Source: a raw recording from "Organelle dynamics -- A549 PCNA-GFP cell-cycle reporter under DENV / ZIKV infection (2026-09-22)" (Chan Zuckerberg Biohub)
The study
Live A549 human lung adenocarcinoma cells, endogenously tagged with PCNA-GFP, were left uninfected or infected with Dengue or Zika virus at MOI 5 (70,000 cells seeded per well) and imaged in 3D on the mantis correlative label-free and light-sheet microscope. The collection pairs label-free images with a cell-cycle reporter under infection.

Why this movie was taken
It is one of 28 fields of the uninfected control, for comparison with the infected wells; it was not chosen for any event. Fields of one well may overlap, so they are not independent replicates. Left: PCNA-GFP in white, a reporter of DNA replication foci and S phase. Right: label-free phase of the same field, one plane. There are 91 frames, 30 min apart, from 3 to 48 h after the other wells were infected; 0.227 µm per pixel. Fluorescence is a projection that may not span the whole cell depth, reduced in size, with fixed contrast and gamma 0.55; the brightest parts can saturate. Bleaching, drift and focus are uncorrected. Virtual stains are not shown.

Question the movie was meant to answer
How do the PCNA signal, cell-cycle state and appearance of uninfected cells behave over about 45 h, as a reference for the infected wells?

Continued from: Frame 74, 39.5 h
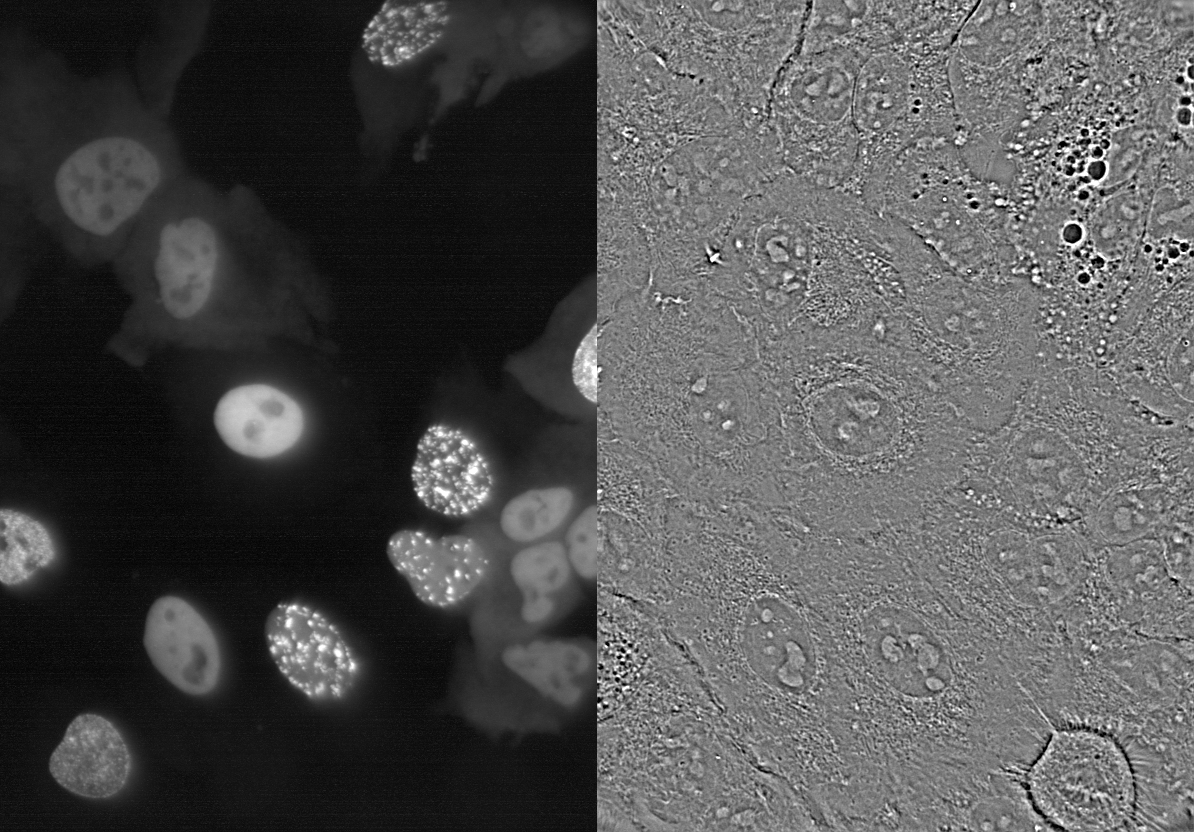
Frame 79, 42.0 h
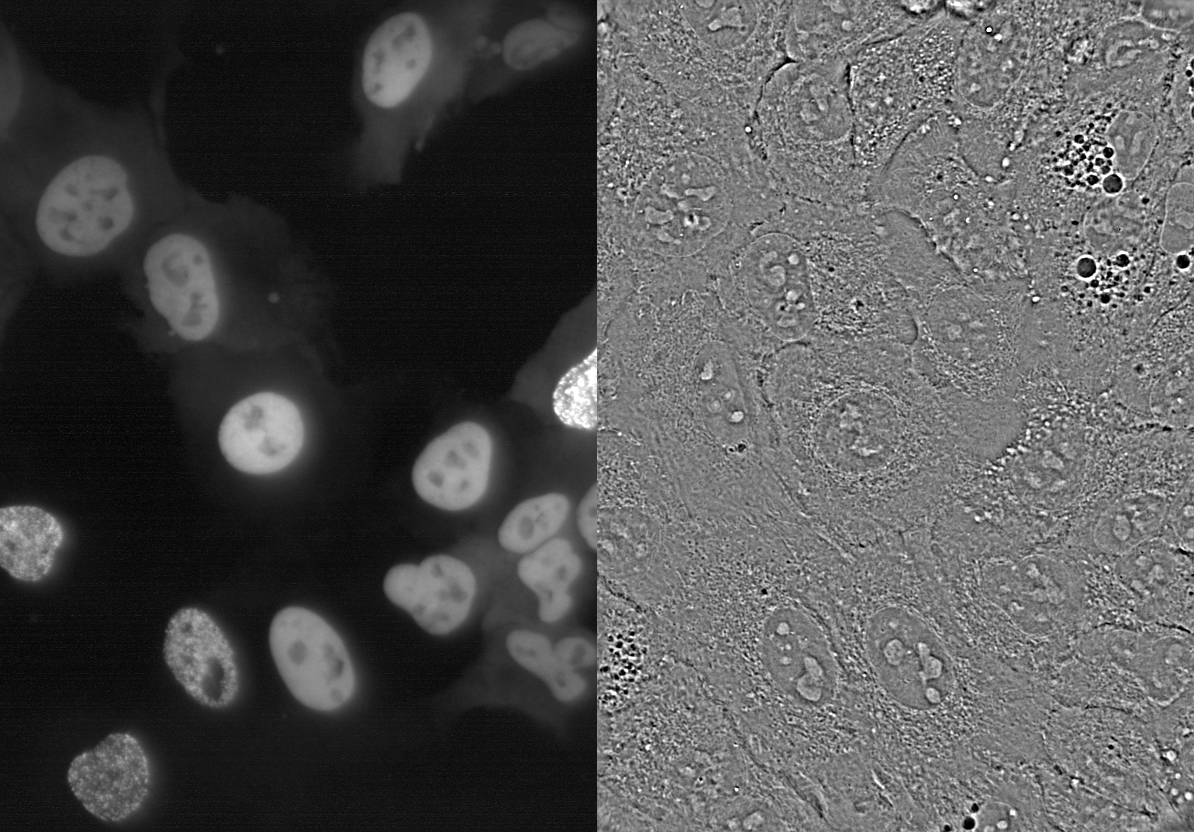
Four nuclei finish replicating within about an hour and enter G2. The lobed daughter and the nearby oval keep only a few foci at 40.0 h, while the lobed nucleus's rounded sister and the indented upper-margin nucleus reach that stage at 40.5 h. Free PCNA recovers as the last clamps come off. The lobed daughter replicated for about 16 h and its sister about 14 h, so the sisters' 2.5 h offset at S entry shrank to an hour or less.

The lowest cell's second daughter finally enters S: faint foci at 40.0 h, dense ones by 40.5 h. Its G1 lasted about 28.5 h, nearly twice its sister's 15.5 h, so it was delayed or temporarily quiescent rather than permanently arrested. In other A549 cultures some unperturbed cells enter a reversible, p21-dependent pause after mitosis [PMC11876327], but nothing here reports p21.

The marginal family's four nuclei remain in G1 about 8 h after division, already longer than their mothers' 6-7.5 h. The central nucleus stays in G2.

The rounded cell blebs at 40.0 h and flattens by 40.5 h, fitting mitotic exit.

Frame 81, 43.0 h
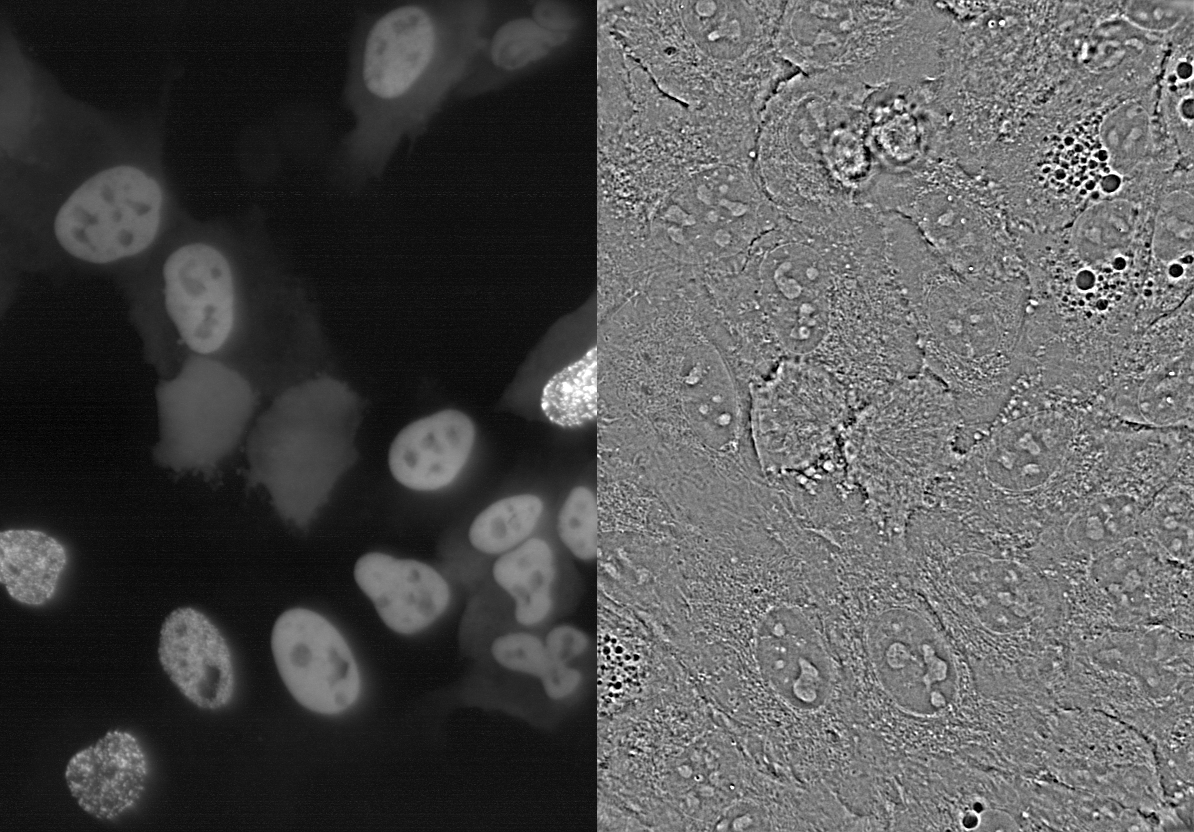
The central cell divides, ending a G2 of about 5.5 h counted from its last PCNA foci. Its nucleus is intact at 42.0 h. By 42.5 h the envelope has broken down, diluted PCNA fills the contracted, fibre-tethered cell, and a narrow dark bar marks the metaphase plate across its long axis. At 43.0 h two daughters lie apart along that axis, already spreading with ragged edges, so breakdown through cleavage took under 1 h. Neither daughter concentrates PCNA in a nucleus yet, so functional envelopes and import have probably not been restored.

A cell above it with barely detectable PCNA-GFP becomes almost spherical by 42.5 h and is a pair of small, blebbing bodies at 43.0 h. This fits cytokinesis better than apoptosis, though respreading is needed to confirm it. It rounds more completely than the central cell, perhaps because crowding or weaker adhesion limits its spread.

The marginal family's four nuclei remain smooth in G1, about 9 h after division, while the lowest cell's late-starting second daughter keeps replicating.

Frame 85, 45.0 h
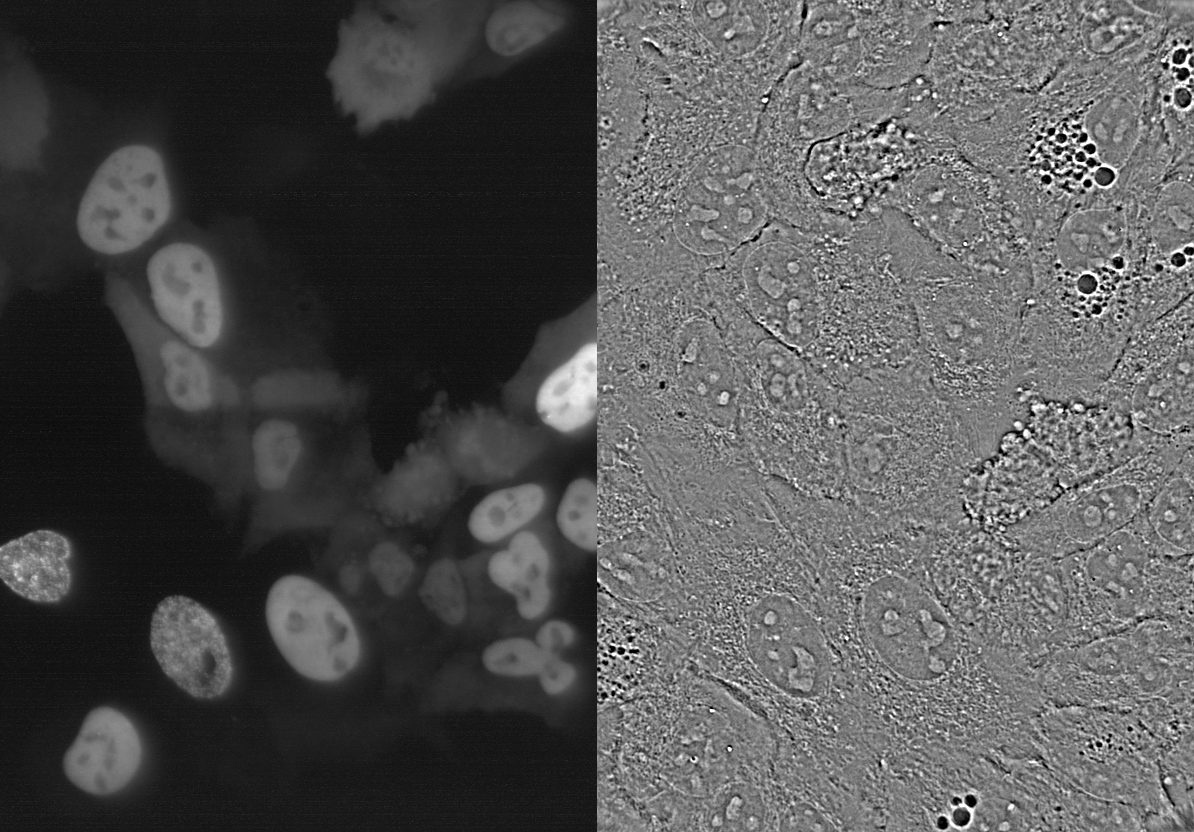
The former neighbour's two daughters enter mitosis about 30 min apart, close to the offset they had when replication ended. The lobed daughter's nucleoli blur at 43.5 h, suggesting prophase. By 44.0 h, after a G2 of about 3.5-4 h, its envelope is gone and two parallel dark bands lie well apart in a nearly spherical cell: the chromosome sets exclude PCNA and are already separating in anaphase. By 44.5 h it is two blebbing daughters, and by 45.0 h small nuclei concentrate PCNA. A third, smaller PCNA-positive body lies beside them, possibly a micronucleus or a nuclear lobe. The rounded sister's nucleolar shadows blur at 44.0 h, suggesting prophase; PCNA is cytoplasmic at 44.5 h and two blebbing lobes are separating by 45.0 h.

The indented upper-margin cell breaks down its envelope by 43.5 h and respreads with a faint nucleus by 45.0 h. The central cell's daughters restore nuclear PCNA from 43.5 h.

The earlier-starting lower-corner daughter ends S by 44.5 h, after about 13 h, and a bright marginal nucleus is nearly smooth by 45.0 h. The blebbing pair above has not clearly respread, so its fate stays open.

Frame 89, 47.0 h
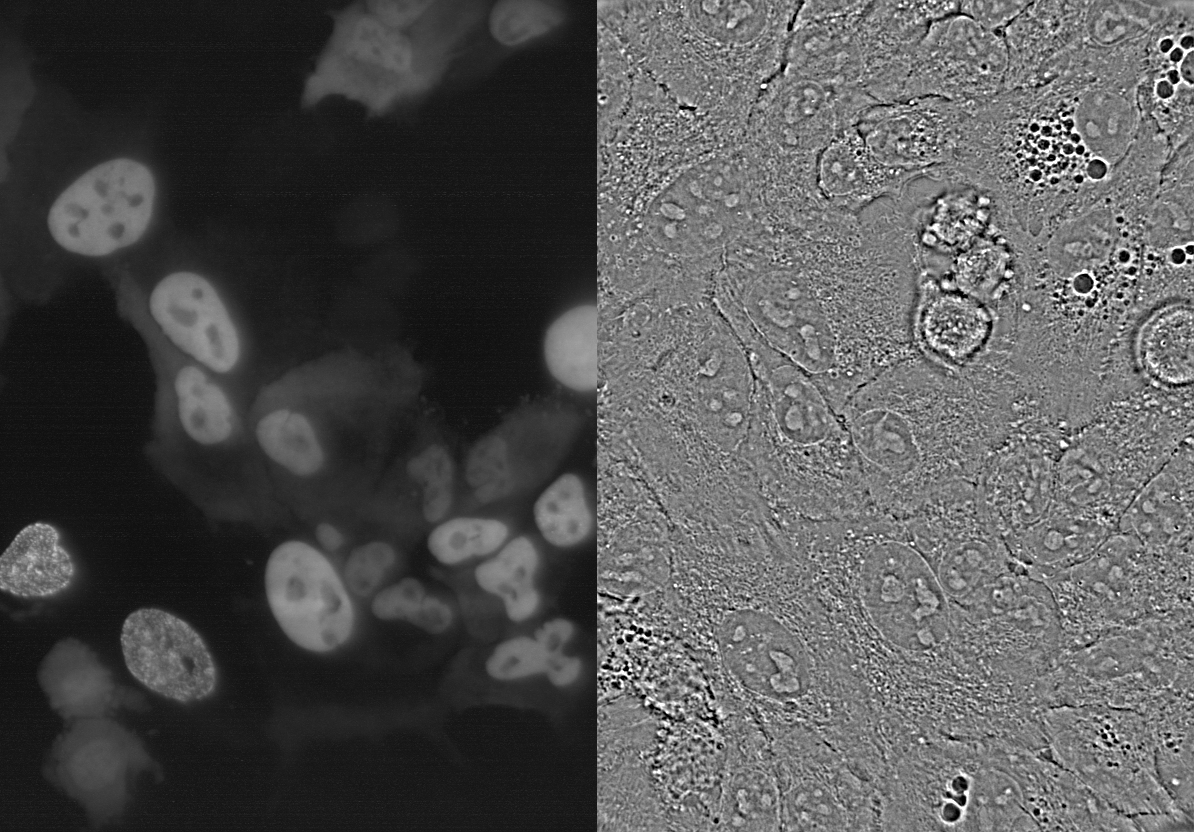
The earlier-starting lower-corner daughter, replicating until about 44.5 h, breaks down its envelope by 46.0 h and is two PCNA-filled bodies at 47.0 h. Its G2 of about 1-1.5 h is as short as its mother's, though one lineage cannot show inheritance. The bright marginal cell also enters mitosis by 47.0 h: PCNA fills a sphere without nucleolar shadows, about 2 h after replication ended.

The former neighbour's granddaughters rebuild nuclei. In the lobed line, one daughter nucleus is itself constricted by 46.0 h, and the small separate body keeps its PCNA, so it is probably an import-competent micronucleus. This favours missegregation over squeezing, without proving it.

One nucleus, probably of the marginal family, becomes speckled at 47.0 h, suggesting S entry about 13 h after division, twice its mother's G1.

The earlier blebbing pair respreads with nuclei, supporting cytokinesis. A neighbouring PCNA-poor cell rounds at 46.5 h and becomes two blebbing bodies by 47.0 h, probably dividing, while another rounds beside it.

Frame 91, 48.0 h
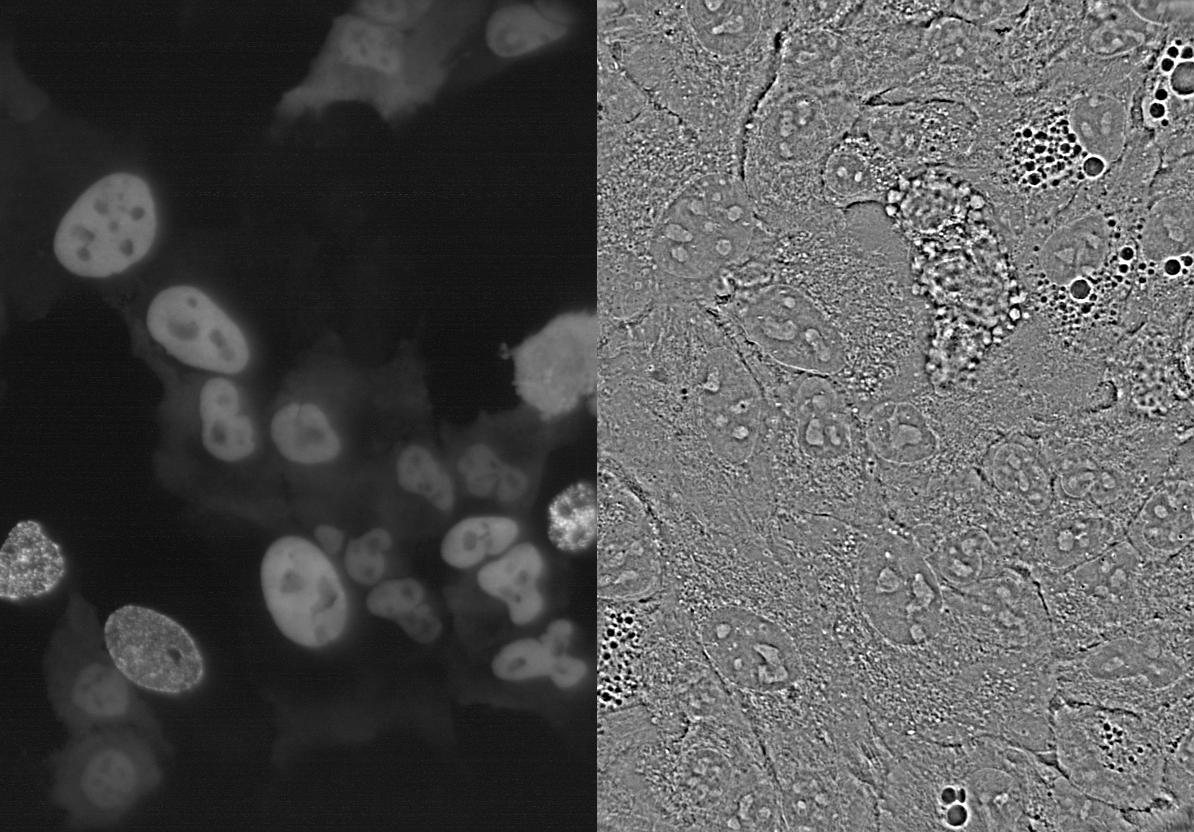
One nucleus at the margin, probably the marginal-family nucleus speckled at 47.0 h, loads PCNA into many bright foci by 47.5 h, confirming S entry. Nearby compact nuclei, probably its kin, stay smooth in G1.

The lower-corner pair form nuclei with nucleoli by 48.0 h as PCNA returns from the cytoplasm. The bright mitotic sphere turns ragged and blebs while PCNA still fills it, probably during mitotic exit, although its daughters are not resolved. The second rounded PCNA-poor cell also becomes blebbing bodies by 47.5 h, probably dividing.

A smooth nucleus, perhaps a central-cell daughter, develops a waist yet keeps its PCNA. Squeezing or cell spreading could therefore lobe nuclei in interphase, so the constriction in the lobed line is weaker evidence for missegregation than its persistent small body.

As a reference, this field's uninfected cells keep cycling: well-timed G1 phases last from 6 to nearly 29 h, S 13-17 h and G2 about 1-7 h, with blebbing common after division.

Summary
These unsynchronised A549 cells cycle continuously, and PCNA-GFP follows them because the clamp loads at replication forks and is freed when copying ends. G1 and G2 nuclei hold smooth PCNA outside nucleoli. S-phase nuclei gather it into foci, which end coarse over a depleted nucleoplasm (39.5 h) before the free pool recovers, often with a few small foci lingering for 0.5-2 h. At envelope breakdown PCNA dilutes through the cell, and daughters re-import it as nuclei reform.

Four nuclei were replicating at 3 h. Labelled cells divided at about 7-8, 11, 16 and 23 h, probably also at about 13.5 h at the margin, with more from 33 h onward. The upper oval entered S at 15.5 h, finished near 33 h and divided by 37 h. The former neighbour's lobed daughter completed a whole cycle, from 16 to 44.5 h. Breakdown through cleavage often took under 1 h. By 48 h the field was more crowded, with some nuclei in S, several in early G1 and a rounded cell probably leaving mitosis.

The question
The movie answers partly. PCNA pattern separates S phase (3, 15.5, 31, 39.5 h) from mitosis (metaphase bar, 15.5 h; anaphase bands, 44 h) and smooth G1/G2, which only lineage can tell apart. Well-timed phases lasted from 6 to nearly 29 h in G1, 13-17 h in S and about 1-7 h in G2, so G1 varied most. These favour completed phases, since arrivals, departures and phases open at 48 h were cut off. Appearance also varies without virus: cells round, bleb heavily after division, carry large droplets and form lobed nuclei, so none of these alone indicates infection. No labelled cell clearly died, but PCNA-poor cells cannot be staged, some fates at the margins and the end stay open, and one field is a small sample.

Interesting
1. Sister timing differs by family. The marginal pair entered S within about 1.5 h, but the lowest cell's daughters entered after about 15.5 and 28.5 h in G1, and the lower-corner sisters after 8.5 and probably 13.5 h. Inherited p21 or DNA damage could delay one sister: other A549 cultures show spontaneous, reversible p21-dependent quiescence [PMC11876327]. Timings of the first two pairs are fairly sure, cause unknown. Test: CDK2 and p21 reporters with 53BP1 across many pairs.

2. A lobed nucleus replicated on schedule and divided, then left a small PCNA-positive body (45-48 h). This may be a micronucleus that still imports protein. I am moderately sure; a connected lobe is possible, and other nuclei lobed in interphase. Test: H2B and lamin imaging in 3D, and centromere probes.

3. Two neighbouring droplet-laden cells lived on. One rounded at the margin at 32.5 h; the other rounded at 34.5 h and by 37 h was two flattening bodies, each with its own nucleus and droplet cluster. I am fairly sure that this second cell divided and shared its droplets; the first probably divided too. Whether the droplets are lipid or vacuoles is unknown, and they looked smaller afterwards. Test: neutral-lipid and endolysosomal dyes with a chromatin label.

